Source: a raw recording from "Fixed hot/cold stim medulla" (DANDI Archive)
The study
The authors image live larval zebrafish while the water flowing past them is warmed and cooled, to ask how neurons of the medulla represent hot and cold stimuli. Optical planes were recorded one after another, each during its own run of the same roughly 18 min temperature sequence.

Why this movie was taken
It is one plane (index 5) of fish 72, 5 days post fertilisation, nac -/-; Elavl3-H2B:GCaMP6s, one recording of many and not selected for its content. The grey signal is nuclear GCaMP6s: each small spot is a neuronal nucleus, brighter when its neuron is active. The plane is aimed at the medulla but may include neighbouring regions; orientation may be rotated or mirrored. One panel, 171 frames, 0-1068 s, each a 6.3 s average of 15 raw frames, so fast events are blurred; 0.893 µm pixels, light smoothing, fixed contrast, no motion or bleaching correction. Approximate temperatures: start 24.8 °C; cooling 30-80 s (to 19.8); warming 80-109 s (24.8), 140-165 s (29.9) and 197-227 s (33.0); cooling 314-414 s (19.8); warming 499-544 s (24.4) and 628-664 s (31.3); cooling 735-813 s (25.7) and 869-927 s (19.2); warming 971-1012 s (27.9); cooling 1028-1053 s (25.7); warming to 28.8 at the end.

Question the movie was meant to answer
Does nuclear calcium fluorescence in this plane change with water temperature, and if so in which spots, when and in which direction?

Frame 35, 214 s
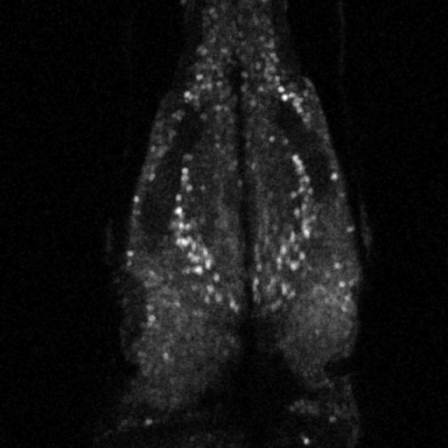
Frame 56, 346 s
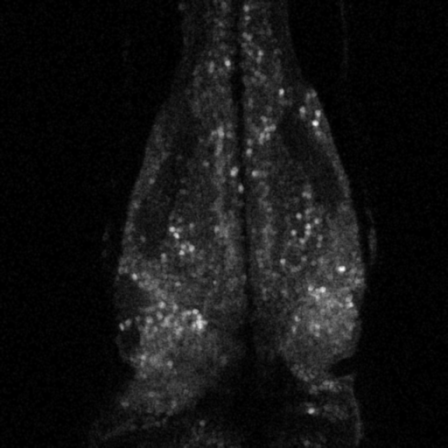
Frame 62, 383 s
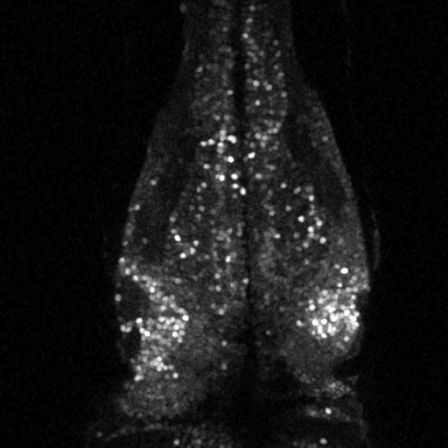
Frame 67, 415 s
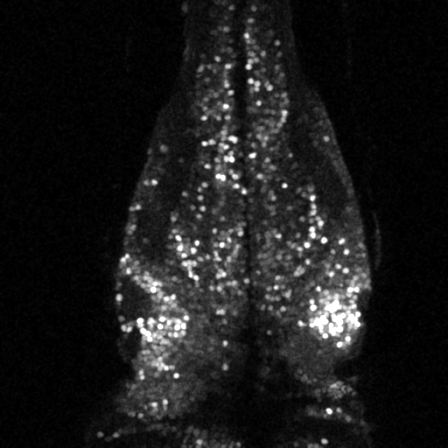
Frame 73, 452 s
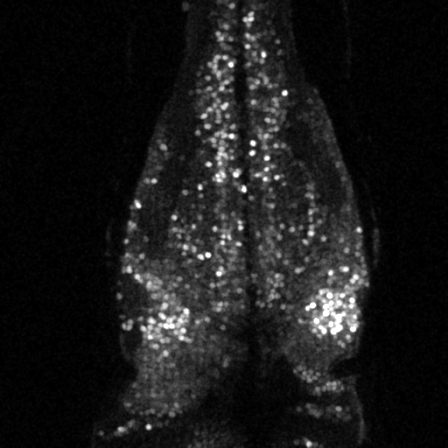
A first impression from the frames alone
Neurons along one border respond to both thermal extremes, but different cells serve heat and cold. Seen: continuous bilateral chains curving toward the midline at 214 and 666 s, when the water is above about 30 °C, and a sparser set along the same border at 396-427 and 911-942 s, below about 22 °C. My notes found each set recurring and the heat-cold overlap at chance. No chains appeared after the 140-165 s warming to 29.9 °C. Inference: this zone may hold two interleaved populations with high thresholds, one for each extreme, possibly feeding shared escape or arousal output, while the lateral clusters code milder cold. A simpler reading is that temperature-linked depth drift swaps which cells are in view.

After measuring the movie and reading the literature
Heat and cold cells confounded by focus drift
Rows of hindbrain neurons light up on both sides of a young zebrafish's brain in heat and in cold, but the imaged depth appears to shift with the water's thermal history, so this movie cannot show whether the two extremes really use different cells, and in a second fish many of the same cells respond to both.

The test that would decide this, following the same nuclei in three dimensions at both extremes, cannot be run on single planes. My partial substitute was mixed.

Seen: a bilateral band beside the medullary neuropil lights up in heat and in cold. Among 92 registered nuclei, heat and cold sets each recur (rho 0.54, 0.72), and only 6 nuclei respond to both, with 13.7 expected. That is below chance, not at chance as noted.

The focal state also differs. Texture of pixels that never brighten repeats within heat (0.93) and cold (0.91) but matches at only 0.31-0.49 between them. Two plateaus near 25 °C match at 0.96, while an epoch at 25-26 °C reached from the hot side matches them at 0.58-0.59 and the cold plateaus at 0.81-0.85. Cold-like epochs look more like plane 9 of this fish. Of 29 heat-only nuclei, 20 are visible in the heat-like plane and 8 in the cold-like one. That a depth shift causes these changes is inferred.

Does focus explain the split? In the first cooling, whose plane matches heat better, 15 of 35 heat cells respond, about chance (16.7). Among 33 nuclei visible in both planes, 2 of 9 heat cells are also cold-responsive (4.4 expected, p 0.12): weaker evidence, but not reversed. In plane 9 the same test still shows separation, 1 of 12 (4.4 expected, p 0.014), though its heat response was seen in one episode only. Fish 85, with the best match (0.74), goes the other way: rho 0.45, 17 of 30 heat cells also cold, a count not itself significant. Fish 62 is inconclusive. Four planes from three fish cannot decide.

The high-threshold reading fares worse. Heat cells fall silent while water stays near 32 °C, and they are over-represented in three of four bursts outside the hot ramps: 27, 16 and 19 of 35 at frames 51, 87 and 159, but not significantly at frame 2 (18 of 35). A motor or arousal component is plausible, but continuous smear did not track the signal and no tail was recorded.

Averaging and single-plane excerpting could have produced the split; they could not have produced the repeating chains. Nearest known work opened: mixed heat-cold tuning in mouse lamina I (PMC8374708) and axial-motion artefacts changing apparent tuning (PMC7318612). What remains new is the place, and that is provisional. No source paper was found.

Verdict: chains real; overlap misdescribed; simple high threshold unlikely; different cells for heat and cold undecided, with drift a likely (0.8) substantial contributor and about 0.5 likely to explain most of it.

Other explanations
1. Two truly distinct heat and cold populations: about 0.4 as main cause. For: deficit persists in plane 9 among nuclei visible in both planes (1 of 12, p 0.014); different time courses; fish 62 leans that way. Against: fish 85; first cooling at chance; the two significant cases are one fish and have the worst focus match (0.32, 0.35).
2. A partly shared, broadly tuned column: about 0.3. For: fish 85, rho 0.45 overall and 0.48 (p 0.008) among 29 nuclei visible in both planes; fish 62 among 46 such nuclei, rho 0.37 (p 0.01), though with only 1 heat cell above threshold. Against: fish 85 count is not significant (17 of 30, OR 2.1, p 0.21; at a lower threshold 26 of 39, p 0.004); negative in both fish-72 planes.
3. Motor or arousal bursts contribute to the heat signal: about 0.6. For: heat cells over-represented in 3 of 4 non-hot-ramp bursts (frames 51, 87, 159; not frame 2), at or next to smeared frames. Against: no tail recording; frame 106 is not clearly smeared; smear does not correlate with the heat trace overall (rho 0.04) or above 27 °C (0.00).
4. Simple threshold above 30 °C: unlikely. Silent at a steady 32 °C; fish 85 responds on the first ramp to 30.9 °C.
5. Noise alone: rejected for the chains by repeat correlations.

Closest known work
PMC8374708 (opened), nearest biology: mouse lamina I projection neurons; 16 of 21 heat-responding cells also respond to cooling, 16 of 60 cold cells to heating. Same: mixed thermal tuning in second-order neurons. Differs: mouse spinal cord, noxious heat. New here, if it holds: the place, a bilateral zebrafish medullary border column.
PMC7318612 (opened), nearest artefact: axial motion in two-photon imaging; correction changed apparent running-speed correlation. Differs: mouse synapses, locomotion. New here: the drift follows thermal history in a temperature-tuning experiment.
PMC10624821 (opened): Drosophila second-order neurons with ON responses to heating or cooling, linked to escape. Differs: insect; they track rate of change.
PMC5025543 (not opened, abstract): larval zebrafish behaviour to heat and cold.
Searches covered only open titles and abstracts; relevant zebrafish temperature papers may be missing.

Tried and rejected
Rigid and patch registration left 1-3 px residual shifts differing between hot and cold; flow registration replaced it; one script returned nothing. Sorting nuclei by local focus match failed to order overlap cleanly: pooled over four movies, 12 of 62 heat cells overlap cold below match 0.6 and 17 of 37 above, but 16 of those 17 are from fish 85. The visible-in-both test gave mixed results. Smear as a continuous movement index did not track the heat signal.
Processing: 15-frame averaging blurs bursts and mixes moments of movement; single-plane excerpting without depth correction could by itself make one set of cells vanish at each extreme. Smoothing and fixed contrast cannot create repeating chains; saturation is 0.05% of pixels.

